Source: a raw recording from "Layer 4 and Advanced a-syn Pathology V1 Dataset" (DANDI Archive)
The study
Alpha-synuclein preformed fibrils, which seed Lewy-like aggregates, were injected into mouse primary visual cortex (V1). Neuronal calcium was then imaged there in vivo, in layer 4 at 3-6 months after injection and, in other mice, at an advanced stage of pathology.

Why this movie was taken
It is one of many recordings, a spontaneous activity run in live Scnn1a-Cre:GCaMP8s mouse 1001, 3 months after injection. The file does not say whether this mouse got fibrils or was a control. Two-photon imaging shows GCaMP8s, targeted mainly to layer 4 excitatory neurons; it brightens when they fire and does not label aggregates. Left: fluorescence, fixed contrast. Right: the same field as dF/F above each pixel's 30th percentile in this clip, black 0% to white +74%; fine speckle is noise and embossed edges are tissue motion. The clip is an excerpt (raw frames 421-1020 of 3000, recorded at 10 Hz), with 4 raw frames averaged per movie frame: 150 frames, 0.4 s apart, 0 to 59.6 s on the clip's own clock. Frames were rigidly aligned and smoothed, so very brief events are blurred. Scale is not recorded; the picture may be rotated or mirrored.

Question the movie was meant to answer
Which cells in this field change in calcium during a spontaneous run, when, and are any changes shared between cells?

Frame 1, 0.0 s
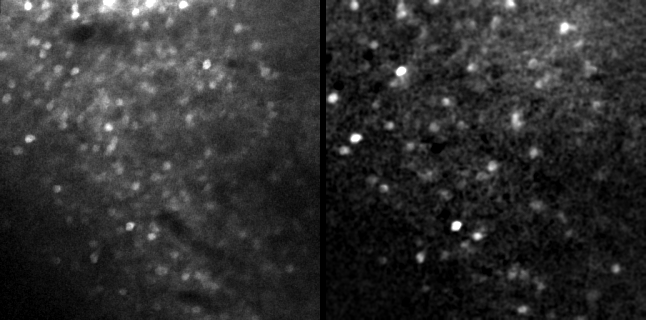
These are mostly layer 4 excitatory neurons of mouse V1, which in a healthy circuit receive thalamic input, excite one another and pass activity to other layers, with local inhibition keeping firing sparse. When a neuron fires, calcium enters through voltage-gated channels and binds GCaMP8s. The fluorescence then outlasts the spikes, so a soma bright in dF/F reports recent firing. Labelled somata sit in a haze of neuropil, meaning dendrites, axons and out-of-focus cells, and the dark gaps are probably blood vessels.

The run asks which neurons become active spontaneously, and whether they do so together. Seeded alpha-synuclein could disturb this by altering synapses or excitability, but this mouse's treatment is unknown and aggregates are unlabelled.

The network is already active as the clip opens. A handful of scattered somata are far above their own baselines, more are modestly raised, and most are near rest. Resting brightness is a poor guide to activity: a conspicuous elongated soma left of centre lies below its own baseline, so its brightness here reflects indicator level or steady calcium rather than a fresh burst. The brightest upper-field soma is raised by about 35%, much of it shared with the haze around it. The neuropil is slightly raised, most in the upper part, perhaps from shared input. One frame cannot show whether the active cells fired together or are decaying from separate earlier events.

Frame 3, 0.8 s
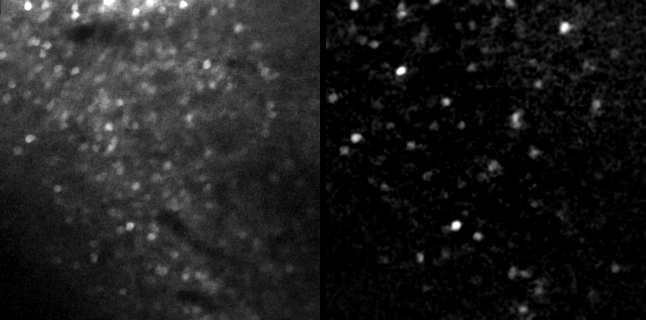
The network is settling after activity that preceded the clip. Most raised somata lose signal over 0.8 s, as expected when firing slows and calcium is pumped out and leaves GCaMP8s. The decline is not uniform. A strongly active neuron at the left edge loses about 40% of its signal by 0.4 s and half by 0.8 s, and its neighbour below falls more slowly, by about a third. Three of the strongest stay near the display ceiling, which hides some decay: under it the upper-left one falls by about a quarter, while the upper-right one holds steady and is probably still firing. Two moderately active neurons, one left of centre and one near the right edge, instead brighten at 0.4 s and then dim, suggesting brief additional firing while others decline.

The neuropil also falls, most clearly in the upper field, so a shared input or local axonal and dendritic activity may be ebbing. The tissue holds its position across these frames, and somata stand out more simply because the haze around them thins, so motion is a poor explanation here. The cell-to-cell differences argue against it too.

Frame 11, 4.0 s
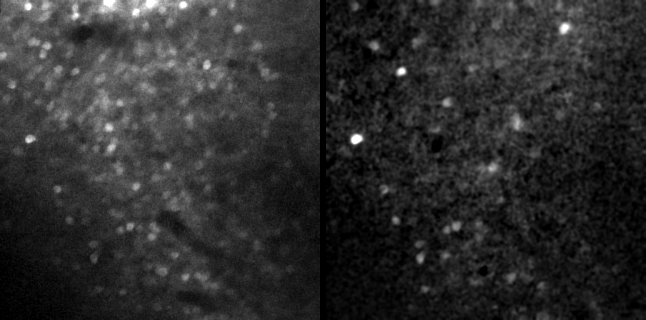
A few neurons are now staying active while others fall silent, so the general settling has given way to cell-specific activity. Two of the strongest, one near the upper right and one at upper left, remain high for over 3 s. A neuron at the left edge climbs further, to about 90% above its baseline. GCaMP8s typically loses much of its signal within about a second after spikes, so these cells are probably still firing, although clipping at the display ceiling hides part of their time course. The strong lower-central neuron instead fades gradually, from nearly 100% at the start to about 60% at 2.4 s and under 40% by 4.0 s, as if its firing tapers off rather than stopping at once. A neuron at upper left jumps at 3.2-3.6 s, when no clear group joins it.

The diffuse rise at 1.6-2.0 s vanishes by 2.4 s and returns at 3.6-4.0 s. Dark cell-sized spots stand out against it at 4.0 s, but those I can follow were already below baseline in the quiet frames, where black hides them, so they do not mark a sudden movement. The tissue shifts only slightly and the haze brings no loss of structural contrast, so real neuropil activity, perhaps linked to animal movement, is as plausible as a focus change. This haze alone is not evidence of somatic synchrony.

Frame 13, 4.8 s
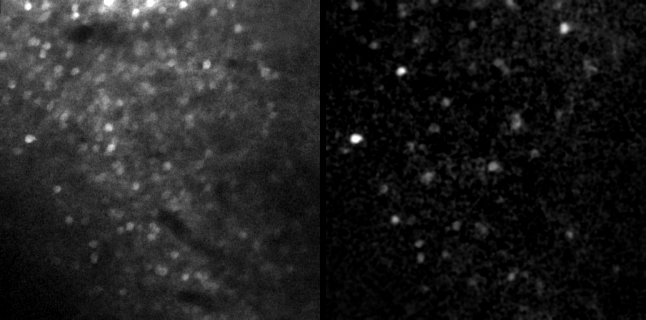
Activity is still carried by individual neurons rather than by the field as a whole. The three strongest cells, at the left edge, upper left and upper right, stay high, so they are probably still firing; under the display ceiling the left-edge cell peaks near 100% at 4.4 s and eases slightly. An upper-central neuron brightens abruptly at 4.4 s and loses about half of that signal by 4.8 s, as expected if a brief burst let calcium in and the cell then cleared it. A neuron left of centre and a fainter one at lower right become distinct only at 4.8 s, so these onsets are staggered rather than shared.

The diffuse neuropil signal falls at 4.4 s and is nearly gone by 4.8 s. The dark spots vanish with it, but the bright soma left of centre is still below its baseline; it is no longer visible as a spot because its surroundings have fallen to black too. Their disappearance is therefore no sign that the tissue moved back. The neuropil fall could be ebbing shared input, and the weak onsets at 4.8 s are small enough to need repetition before they count as firing.

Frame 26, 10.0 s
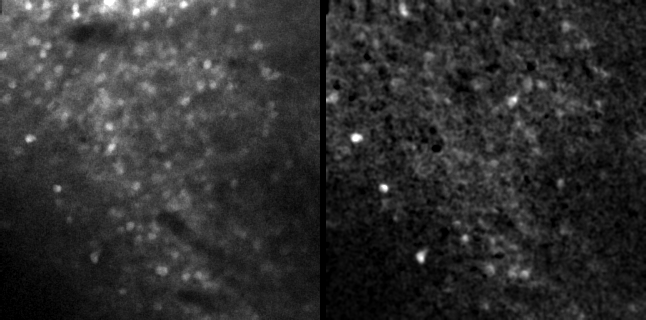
Sustained firing is passing from one set of neurons to another, without a common switch. Of the three cells that had stayed high, the upper-left neuron is still strong at 5.6 s but much dimmer by 6.4 s. The upper-right one holds, rebounds at 8.8 s, then halves by 9.6 s and is only modestly raised at 10.0 s. These separate endings suggest that each cell's own input or excitability, rather than one network-wide shutdown, ended its firing. The left-edge neuron dips at 6.4 s, then climbs to its highest level, about 125% near 8.0 s, so it fired anew. Below it, one neuron rises at 5.6 s and again by 10.0 s. A lower-left neuron brightens abruptly at 7.6 s, eases, and peaks at 10.0 s, and a lower-central one climbs from 8.8 s, before the final haze.

The neuropil is quiet at 6.4-8.0 s, then rises diffusely, most at 10.0 s. Here the tissue really does move: the field shifts and many dark spots appear together on normally bright cells. Real shared input may contribute, but the right-of-centre neuron that appears only with this shift is not secure evidence of co-activation.

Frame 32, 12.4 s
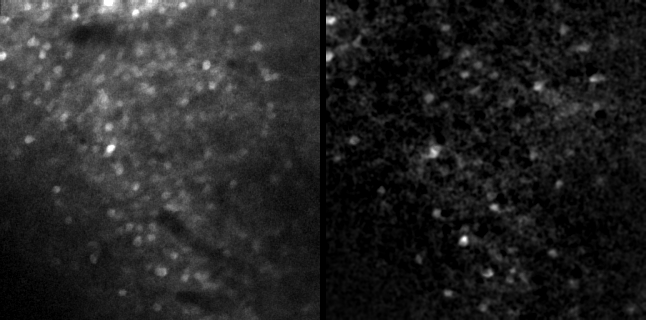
Firing is handing over again: the three neurons on the left side that dominated at 10.0 s fall towards rest, each on its own schedule. The left-edge neuron declines steadily, from about 80% to 20% between 10.0 and 12.4 s, which is slower than calcium clearance after a single burst, so its firing probably tapers. The one below it fades gradually too, and the lower-left neuron holds until 10.8 s before falling by 11.6 s. Such staggered endings fit separate inputs or adaptation better than one wave of inhibition.

A lower-central neuron continues its climb to about 60% by 10.8 s and stays high after the haze clears, so it is probably truly firing. A neuron near the right edge appears abruptly at 11.2 s, then decays.

The diffuse signal dips at 10.4 s, rebounds strongly at 10.8 s and thins by 11.6 s. The right-of-centre neuron follows much of this course, so its change remains ambiguous. The bright soma left of centre changes from below to above baseline, passing through a paired dark-bright edge that indicates movement. Its later signal may mix displacement with firing.

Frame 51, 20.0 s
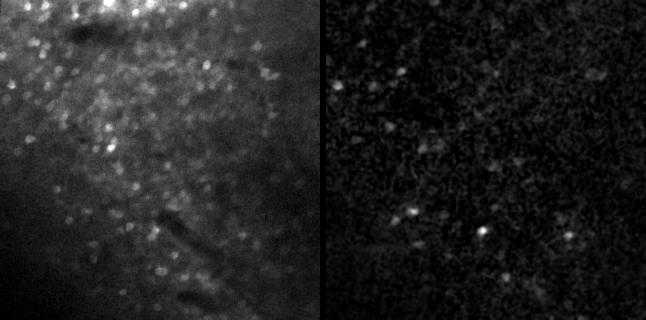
The network passes through a lull and then recruits a new set of neurons, the nearest thing to shared activation so far. The upper-left edge neuron peaks at 13.6 s and then falls, and the earlier lower-central cell fades. By 14.4-15.6 s almost every soma is near baseline and the neuropil is very low. The tissue is steady through this lull, so a brief drop in common drive is the simplest reading.

As the haze returns at 16.0 s a scattered group rises within about a second: several left-side neurons and a lower-central one by 16.0-16.8 s, and a soma in the upper right, bright even at rest, which climbs until 18.0 s. Many stay distinct at 18.8 s, when the neuropil again collapses, so their signal is not just added haze. The tissue jumps at 18.4-18.8 s, but only after most of these onsets.

By 20.0 s they diverge: the upper-right cell is near rest, while a lower-left neuron and the lower-central one, now above 60%, have climbed since 17.6 s. Any common trigger was probably followed by cell-specific firing.

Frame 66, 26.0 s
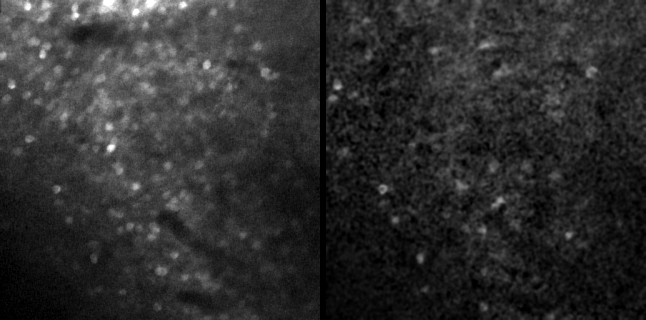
The group recruited from about 16-20 s disperses, and activity falls to a second lull. The lower-central neuron weakens by 20.8 s but stays distinct at 22.0 s, then is faint by 23.2 s; its lower-left companion declines sooner. The lower-right neuron dims at 21.6-22.0 s and rises again to a peak at 22.8 s, suggesting renewed firing. These different courses support cell-specific input after any common trigger.

New activity is brief and local. An upper-central neuron climbs to a peak at 23.2 s and is near rest by 24.0 s, when a different lower-left neuron peaks and then decays slowly. Around 24.4 s most somata and neuropil are low in every part of the field, so a shared fall in drive is likely.

By 26.0 s the neuropil rises broadly. Several raised somata look like rings, as expected when the focal plane crosses a nucleus that excludes the indicator, and streaks resembling processes appear nearby. The tissue is at its steadiest here, so in-plane motion does not explain the rise. Shared input is plausible, but the individual somata are only weakly raised, so co-activation stays tentative.

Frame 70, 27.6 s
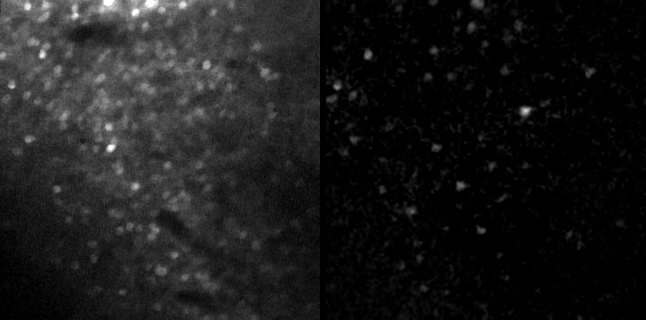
One neuron right of centre in the upper field is now firing strongly, while the broad activity around it subsides. Its soma is barely distinct at 26.4 s, clear by 26.8 s and brightest at 27.2-27.6 s, as expected if a burst keeps calcium entering. A thin process, probably a dendrite, runs from the soma at 26.8-27.2 s, consistent with calcium rising there too. It fades by 27.6 s, when its calcium may have cleared faster than the soma's or it may have left the focal plane. An upper-left neuron also becomes distinct by 26.8 s, but this timing alone does not show shared input.

Two lower-left somata from the 26.0 s group fade by 26.8 s. A central neuron persists throughout, so its activity is probably real; the upper-right cell lasts until 27.2 s, then dims. The neuropil ebbs, then collapses between 27.2 and 27.6 s in all parts of the field at once. The tissue barely moves and inactive cells do not sharpen as it falls, so an ebbing shared signal is likelier than refocusing.

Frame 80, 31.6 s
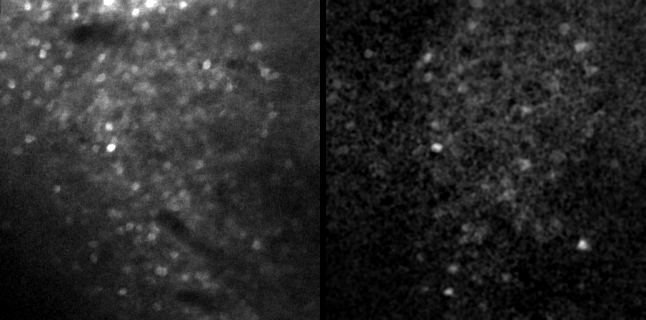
Firing moves through the field as staggered, cell-specific episodes, with one moment of local overlap. The right-of-centre neuron that peaked around 27.6 s fades through 28.8 s and is weak by 29.6 s, as expected when firing stops and calcium is cleared. Two neurons on the left, one at the edge and one above it, have different onsets but both peak at 28.8 s and decline together by 30.4 s. An elongated upper-left soma, which jumps up at 28.4 s, peaks in that same frame, as do weaker cells at upper right. They may share input, but a single joint episode could be coincidence. The elongated soma outlasts the pair and brightens again at 30.8 s, probably from renewed firing.

A bottom neuron switches on at 30.4 s and reaches a first peak at 30.8 s. The bright soma left of centre jumps at 31.2 s while its surroundings are still dark and without its earlier paired edge, so firing is likely. A lower-right neuron, faint at that time, is strong by 31.6 s.

Neuropil collapses at 29.6 s, then returns patchily, first near two upper-right somata, which could be local axonal and dendritic activity. The broader haze at 31.6 s remains ambiguous, although the tissue is steady.

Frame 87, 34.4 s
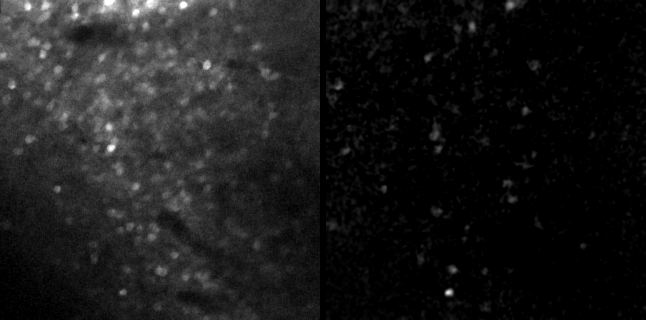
One bottom neuron now fires through a lull that takes in nearly all the rest of the field. It climbs again to about twice its baseline at 32.8 s and, though easing, is still near 60% at 34.4 s, far longer than GCaMP8s should hold signal after a single burst, so its 30.8 s peak was not the end of its episode. Its neighbours are ending theirs: the lower-right neuron halves in just over a second after 31.6 s, as expected when firing stops and calcium is pumped out, while the bright soma left of centre steps down gradually and is low only by 34.4 s. The elongated upper-left soma instead peaks at 32.4 s before fading, so these endings are again staggered.

A central neuron dims at 32.8 s and rises again at 33.6 s, when a few left-side somata also stand out. The haze returns with them in a frame where the tissue jumps, so joint drive is possible but insecure.

Neuropil then collapses by 34.4 s, most completely in the right half. Shared input has probably fallen, though a tilt or axial shift could contribute. The bottom neuron's persistence suggests its own input or excitability sustains it.

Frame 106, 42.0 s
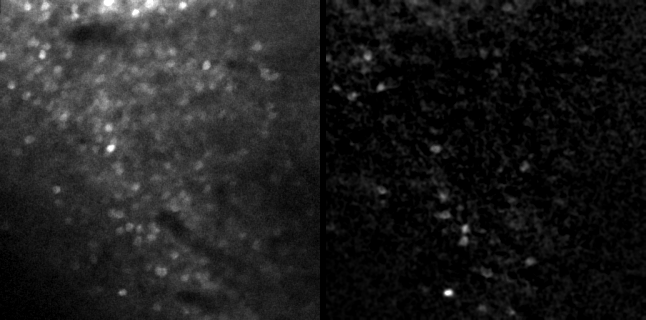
The bottom neuron keeps firing while activity elsewhere changes around it. It sags to about 50% at 35.6 s, climbs again from 36.8 s to about 120% near 38.0 s, and then stays at or above 75% through 42.0 s, in both hazy and quiet frames. That makes focus alone an unlikely cause. Because the signal more than doubles midway, new calcium must be entering, so repeated firing explains it better than slow clearance.

Other episodes stay staggered. A lower-left neuron peaks briefly at 35.6 s. An upper-left one is strong by 36.8 s, peaks at 37.2 s and weakens gradually. One of its neighbours switches on at 39.2 s, ahead of the main haze, and a second follows at 39.6 s; both persist, dimmer, through 40.8 s. This stepwise overlap could reflect shared local input or mutual excitation. The bright soma left of centre is raised again at 40.8-42.0 s, and a lower-central pair becomes distinct at 42.0 s.

At 39.6 s the neuropil rises most in the centre and right of centre, with streaks like dendrites or axons, then nearly vanishes by 40.0 s. The tissue is steady in plane across this pulse, so a local burst of input is plausible, although a small axial shift could add to it.

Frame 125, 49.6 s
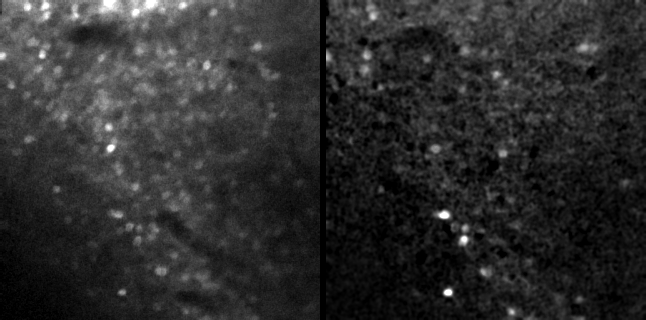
Sustained activity is no longer limited to the bottom neuron. That cell stays near the display ceiling, but beneath it the signal surges and sags repeatedly, between about 65% and 150%, as expected from successive bursts. A lower-central neuron, faint at 42.0 s, switches on at 42.4 s, eases by 46.4 s, then climbs again to about 80% at 49.6 s. This rebound suggests renewed firing rather than one slowly cleared burst.

The nearby pair noted at 42.0 s is not locked together: only its upper member stands out at 44.4 s, while the lower one is strongest at 49.6 s. Being neighbours does not ensure shared drive here. Two upper-left neurons behave differently: they brighten again together at 44.8-45.2 s, when the neuropil is falling silent, and both stay raised to about 48.8 s, so shared local input is plausible. A neuron right of centre rises from 42.4 s, peaks at 43.6 s and fades over about 4 s, so its firing probably tapered off. One above it flickers at 44.0 s and is clear by 45.6 s, again in quiet neuropil, making real firing likely.

Neuropil rises at 43.2 s, collapses by 44.4 s and rebuilds from 47.2 s. The tissue shifts repeatedly at 48.0-49.2 s, so the upper-field cells emerging then are weak evidence of co-activation.

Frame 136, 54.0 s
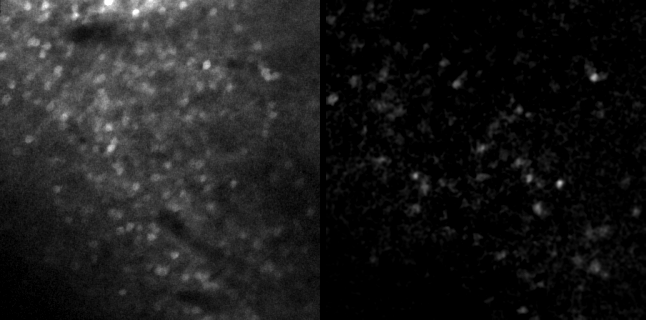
The long-lasting activity in the lower field winds down and firing passes to new neurons on the right. The bottom neuron, raised for about 20 s, has been declining since about 49 s; the display ceiling masks the early fall. It goes from about 110% at 49.6 s to 45% at 52.0 s and reaches baseline near 54 s. The lower-central neuron declines in parallel. So gradual a fall fits firing that tapers, and two cells fading together may be losing shared input. The bright soma left of centre fades and changes shape over the same seconds, however, so a slow focal shift may contribute.

Two neighbours right of centre in the upper field rise together from 50.0 s, the upper one with a process, probably a dendrite. They persist as the haze thins at 51.2 s, then diverge: the upper outlasts the lower. Shared input may have started both, with cell-specific endings. A neuron below them switches on at 50.8 s. Two more, far apart on the right, follow at 51.6 s and 52.0 s; both remain distinct as the neuropil falls, returns at 53.2 s and collapses by 54.0 s, so focus alone is unlikely.

The tissue jumps and blurs at 52.4 s and again at 52.8-53.2 s, when neurons from other parts of the field flicker up together. That burst of joint onsets is therefore probably displacement.

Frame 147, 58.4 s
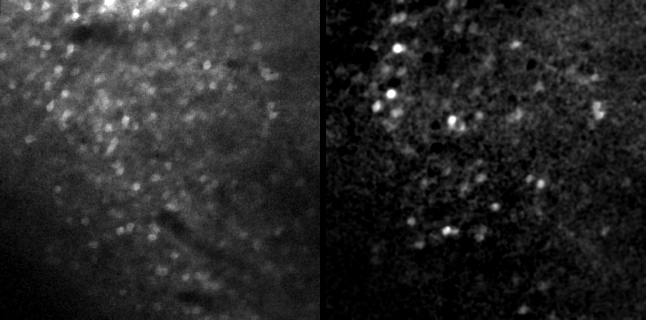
A local group of upper-left neurons is recruited step by step, largely while the neuropil is nearly silent. One neuron brightens by 54.8 s and stays high to 58.4 s, so it is probably still firing. A neighbour above it climbs from faint at 55.6 s to strong by 57.6 s, joined by weaker cells nearby. Because this build-up precedes the haze, shared local input or mutual excitation is plausible, though the onsets are staggered. A neuron left of centre also rises, most sharply at 56.4 s.

Elsewhere neighbours behave separately. In the lower field, one cell flickers at 54.4 s and goes quiet as its neighbour peaks at 54.8 s; by 55.6 s the neighbour is fading and the first is climbing to a strong peak at 56.0 s, after which it weakens but persists. Right of centre, one neuron holds until 56.8 s and dims as its neighbour becomes stronger by 58.4 s.

From 58.0 s the neuropil rises broadly and several neurons across the left and centre step up with it. The tissue is steady in plane from 57 s, and the dark spots I can follow were already below baseline in the quiet frames before. Common drive is therefore a credible cause, but the number of joint onsets is only about what chance overlap could give, and slow focal drift remains possible.

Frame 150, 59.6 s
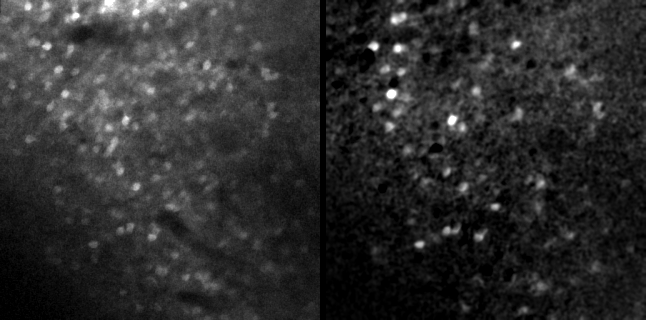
The upper-left group stays active to the end of the clip, but its membership still shifts cell by cell. Its two strongest neurons and the one left of centre remain high at 58.8 s, when the haze largely clears, so probable ongoing firing does not depend on the neuropil. Two weaker neurons between the strong pair also stay distinct then, which strengthens the case for local recruitment, while a neighbour on the group's left eases and then levels off, and the upper of the strong pair begins to decline. Another neuron at the upper-left edge triples its signal from 58.4 to 59.6 s. The tissue holds still meanwhile, so this is probably firing.

Elsewhere, a lower-left neuron brightens by 58.8-59.2 s as the right-of-centre cell weakens. The haze rebuilds by 59.6 s. More neurons are raised together now than at any other moment, but cells settling slowly into a slightly different focal plane could inflate that count, so the weakest risers are insecure.

Across this minute, most secure activity is staggered and cell-specific, with occasional local overlap that could reflect shared input. No clear field-wide somatic burst appears, and none of this identifies fibril treatment.

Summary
Layer 4 excitatory neurons in V1 take thalamic and local input, and inhibition normally keeps their firing sparse. When they fire, calcium enters and binds GCaMP8s, so somatic signal is a delayed, smoothed report of spiking. Here activity moved between small, changing sets of cells. Several strong neurons were active at 0 s, and three on the left dominated by 10.0 s, then faded separately by about 12 s. After a lull at 14.4-15.6 s, a scattered group rose from 16.0-16.8 s, persisted to 18.8 s and dispersed. One right-of-centre neuron peaked at 27.2-27.6 s. A bottom neuron was active from 30.4 s, joined by a lower-central neuron from 42.4 s; both declined gradually from about 49-50 s and were low by 52.4 s. Activity then passed to right-side cells, and an upper-left group built up from 54.8 s to the end. Diffuse neuropil signal rose and collapsed repeatedly across the whole field, usually with no loss of structural contrast, so blur does not explain it.

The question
The movie answers this partly. It shows clearly that individual neurons change at different times: left-side cells at 10.0 s, a right-of-centre cell at 27.6 s, the bottom neuron at 42.0 s and upper-left cells at 59.6 s. Sharing is less certain. The best candidates are the scattered group from 16.0-16.8 s, left-side neurons that peaked together at 28.8 s, an upper-left pair that brightened together at 44.8-45.2 s, two right-of-centre neighbours from 50.0 s and the upper-left group at 54.8-59.6 s. Their onsets or endings often differ, and single episodes could coincide by chance. The joint onsets that clearly exceeded chance, at 52.8-53.2 s, came as the tissue jumped, so motion confounds them; it also confounds the rise at 10.0 s. At 58.0-59.6 s the tissue was steady in plane, but joint onsets only bordered on chance. No secure field-wide burst appears, and treatment effects cannot be judged.

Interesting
1. The bottom neuron stayed raised for about 20 s, through quiet and hazy periods, with surges to about 150% beneath the display ceiling, then declined over about 5 s alongside its lower-central neighbour. Repeated surges point to renewed firing rather than slow clearance. Persistent input or raised excitability could sustain it; the parallel decline could be lost shared input or partly a slow focal shift. I am fairly confident of sustained firing, but not of its cause. In another fibril model, layer 2/3 of somatosensory cortex showed more spontaneous activity and synchrony [PMC8643497], but this mouse's treatment is unknown. Targeted electrophysiology with calcium imaging, and comparison across control and fibril mice, would test it.

2. Upper-left neurons joined stepwise while the neuropil was mostly quiet. Mutual excitation or shared local input is possible; in barrel cortex, correlated ongoing input to layer 4 cells depended on recurrent cortical activity rather than thalamus [PMC5027246]. Confidence is low to moderate from one episode. Correlations across all 3000 frames against time-shuffled data would test recurrence, and single-cell optogenetic stimulation would test coupling.

3. The diffuse signal changed almost equally in every quadrant, and inactive structure brightened with it instead of blurring; three other spontaneous recordings from this dataset behave similarly. Shared neuropil activity is plausible, since neuropil signals are coherent over at least 200 micrometres in V1 [PMC5519560], but a change in overall brightness or small axial motion is not excluded. Real movement is clearest at 10.0 s and 52.4-53.2 s, and a slow change of focal plane is likely at the start and end of the clip. Simultaneous locomotion and pupil recording, a calcium-insensitive reference marker and volumetric imaging would separate them.

